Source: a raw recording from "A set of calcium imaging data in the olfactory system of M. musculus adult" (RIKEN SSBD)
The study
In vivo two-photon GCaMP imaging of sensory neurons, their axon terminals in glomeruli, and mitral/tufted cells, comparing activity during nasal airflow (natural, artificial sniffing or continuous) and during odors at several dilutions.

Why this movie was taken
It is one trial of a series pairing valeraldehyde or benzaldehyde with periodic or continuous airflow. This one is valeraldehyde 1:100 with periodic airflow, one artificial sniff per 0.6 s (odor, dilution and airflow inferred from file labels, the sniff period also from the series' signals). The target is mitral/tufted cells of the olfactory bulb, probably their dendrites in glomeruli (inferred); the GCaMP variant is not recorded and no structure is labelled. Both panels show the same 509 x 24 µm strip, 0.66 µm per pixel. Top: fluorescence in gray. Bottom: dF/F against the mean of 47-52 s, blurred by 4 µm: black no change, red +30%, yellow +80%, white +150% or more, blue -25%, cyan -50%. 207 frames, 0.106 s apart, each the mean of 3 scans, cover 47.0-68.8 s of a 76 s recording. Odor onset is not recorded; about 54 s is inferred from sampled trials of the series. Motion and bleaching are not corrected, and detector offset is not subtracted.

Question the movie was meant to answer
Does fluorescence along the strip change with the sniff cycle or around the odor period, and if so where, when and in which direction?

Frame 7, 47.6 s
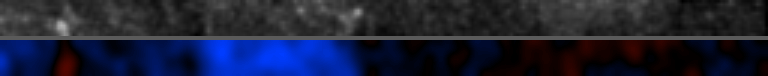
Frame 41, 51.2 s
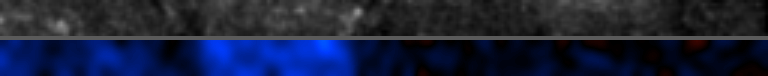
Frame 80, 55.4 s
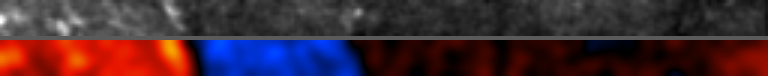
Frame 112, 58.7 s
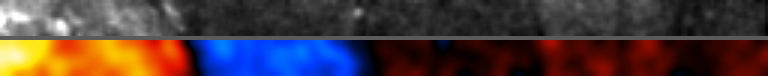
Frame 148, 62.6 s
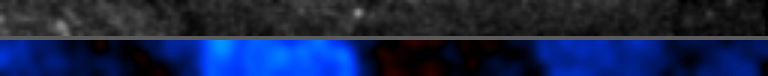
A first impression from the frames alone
The first domain's crest fails no later than the neighbor's excitation appears. Before odor the first domain crested about 0.1 s ahead of the neighbor in each sniff. At the first odor sniff it reaches only its mean at 54.8 s, before or while the neighbor jumps (54.8-54.9 s), and by 55.0 s it is already below its mean while the neighbor is near its peak. If the neighbor's tuft had to fire first and then inhibit the domain laterally, the first crest should have survived with loss beginning one sniff later. Inference: this order favors a direct effect of valeraldehyde on the domain's own sensory axons (for example antagonism or lost mechanical drive), or fast inhibition from glomeruli outside the strip. The 0.1 s sampling, GCaMP lag and an already declining crest leave room for doubt.

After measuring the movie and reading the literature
Cut-short first odor crest occurs with either odor
In four of four trials, a rhythmically active patch of the mouse smell center gave one early, small pulse when odor began, whether the odor went on to silence it (valeraldehyde) or not (benzaldehyde), so the weak first pulse does not show how valeraldehyde suppresses it.

The decisive tests, unaveraged scans, sensory-axon imaging, inhibition block and an airflow trace, were not available. What follows is about what is seen in one strip; mechanism is untested.

In clean air a domain (D) brightens once per 0.6 s sniff, cresting at about 1.37 of its mean. At odor onset in movie 135 it reaches only 1.04 and is at 0.74 by 55.04 s, while its neighbor (N) stands at 2.81. The first reader's numbers are right. The reader inferred that valeraldehyde acts on D's own sensory axons, or through fast inhibition from outside the strip, since inhibition from N should have spared the first crest.

Benzaldehyde, recorded in the same strip, is the control. It excites N more strongly, yet D keeps cycling in 2 of 2 trials. If the low first crest marked the start of suppression, benzaldehyde should leave it whole. It does not: the crest is 1.17 and 1.10, against 1.04 and 1.13 with valeraldehyde. In 4 of 4 trials it comes 0.35-0.39 s after the previous crest, whereas none of 44 clean-air intervals was under 0.5 s. Three-scan averaging cannot make so low a crest: the clean waveform sampled at every phase gives at least 1.27. In the next sniff D reaches 1.08-1.12 with benzaldehyde but 0.62-0.70 with valeraldehyde.

Some measurements go the other way. After its early crest D falls sooner with valeraldehyde (below 0.8 at 0.52 and 0.55 s, against 0.69 s twice), so a valeraldehyde-specific loss probably begins within that first sniff. The order of D's fall and N's rise changes with threshold and is not resolved at 0.106 s per frame; the clean-air lead of D is 0.03-0.07 s, not 0.1 s.

The early crest may be a flow transient at valve opening or a brief drive by odor. D is the first domain to rise in 2 of 2 continuous-airflow movies, which fits both. N's phase persists through odor in the two valeraldehyde trials, but this could not be tested after benzaldehyde.

The cause of the sustained loss is open. N alone is unlikely. Another domain in the strip, T, rises earlier with valeraldehyde, so an excited glomerulus does precede D's fall, though T is later excited by benzaldehyde too. Direct effects remain possible, but valeraldehyde raises D under continuous flow in the one trial opened.

The nearest paper opened, PMC8059884, ties mitral/tufted suppression to reduced glutamate; PMC8578712 favors feedforward inhibition. The presumed source could not be read. The numbers stand, but the inference drawn from the low first crest fails its control.

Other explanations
1. Direct action of valeraldehyde on D's sensory axons as cause of the sustained loss (about 35%, untested). For: odor-specific; D falls within about 0.1 s of onset; receptor-level inhibition is a discussed explanation. Against: under continuous flow valeraldehyde raises D to 1.63 of baseline in 1 of 1 trial and D keeps pulsing.
2. Inhibition from glomeruli other than N (about 45%, untested). For: T rises with or before D's fall in 2 of 2 valeraldehyde trials and about 0.15 s later in 2 of 2 benzaldehyde trials; APV+NQBX-type block (APV+NBQX) eliminates mitral/tufted suppression elsewhere. Against: T is also excited later with benzaldehyde without silencing D, so T alone is not sufficient.
3. Inhibition from N alone (about 10%). Against: N is driven harder by benzaldehyde in 2 of 2 trials, yet D keeps cycling.
4. Motion, focus, bleaching or field-wide flash (<5%). Against: domain-specific changes of opposite sign, repeated; N, R and mid are not raised in step with D's early crest.
5. Cause of the early crest: valve or flow transient (about 50%) or brief odor drive of D (about 50%); not decidable without an airflow trace.

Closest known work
Nearest opened: PMC8059884 (Moran et al. 2021; passages): mitral/tufted calcium suppression is nearly always accompanied by reduced glutamate. Same: odor suppression in mitral/tufted signals. Differs: no clean-air-driven domain compared between two odors at the first odor sniff. Left as new: only the shared early small crest preceding odor-specific silencing, in 4 trials of one strip.
PMC8578712 (passages): suppression persists under GABA-B block and is eliminated by APV+NBQX; authors favor feedforward inhibition.
PMC6597857 (passages): two-photon imaging with artificial inhalation; suppression rare and dependent on baseline activity.
PMC7335155 (passages): antagonism in sensory neurons, for mixtures.
PMC13116878 (passages): cites airflow-induced responses in about 50% of glomeruli.
PMC6367436 (passages): lateral inhibition sparse and cell-type-dependent.

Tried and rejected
Three-scan averaging as the cause of the low crest: the fitted clean-air D waveform, averaged over 3 scans and sampled at all phases, gives crests of 1.27-1.35, never as low as 1.04-1.17, and 0 of 44 clean-air intervals were short; averaging does limit the order of D and N. The window 47.0-68.8 s includes all relevant cycles, so excerpting cannot produce it; no projection is involved.
Alignment on N's rise gave a larger valeraldehyde-benzaldehyde difference than alignment on the last clean crest: the difference is real but its size depends on alignment.
Subtracting the mid region as background was uninformative: mid itself responds to odor (up to 2.06 in 131, falling to 0.59 in 130).
Permanent sniff-clock reset: N's phase is kept through and after odor in 2 of 2 valeraldehyde trials, but post-odor N is too weak in the 2 benzaldehyde trials to test it; D returns 0.02-0.07 s early in all four, and T's phase shifts during odor in the valeraldehyde trials.
Negative template residuals were not read as suppression, since benzaldehyde trials show them too. Brightness was not compared across movies (scaling appears to be per movie).

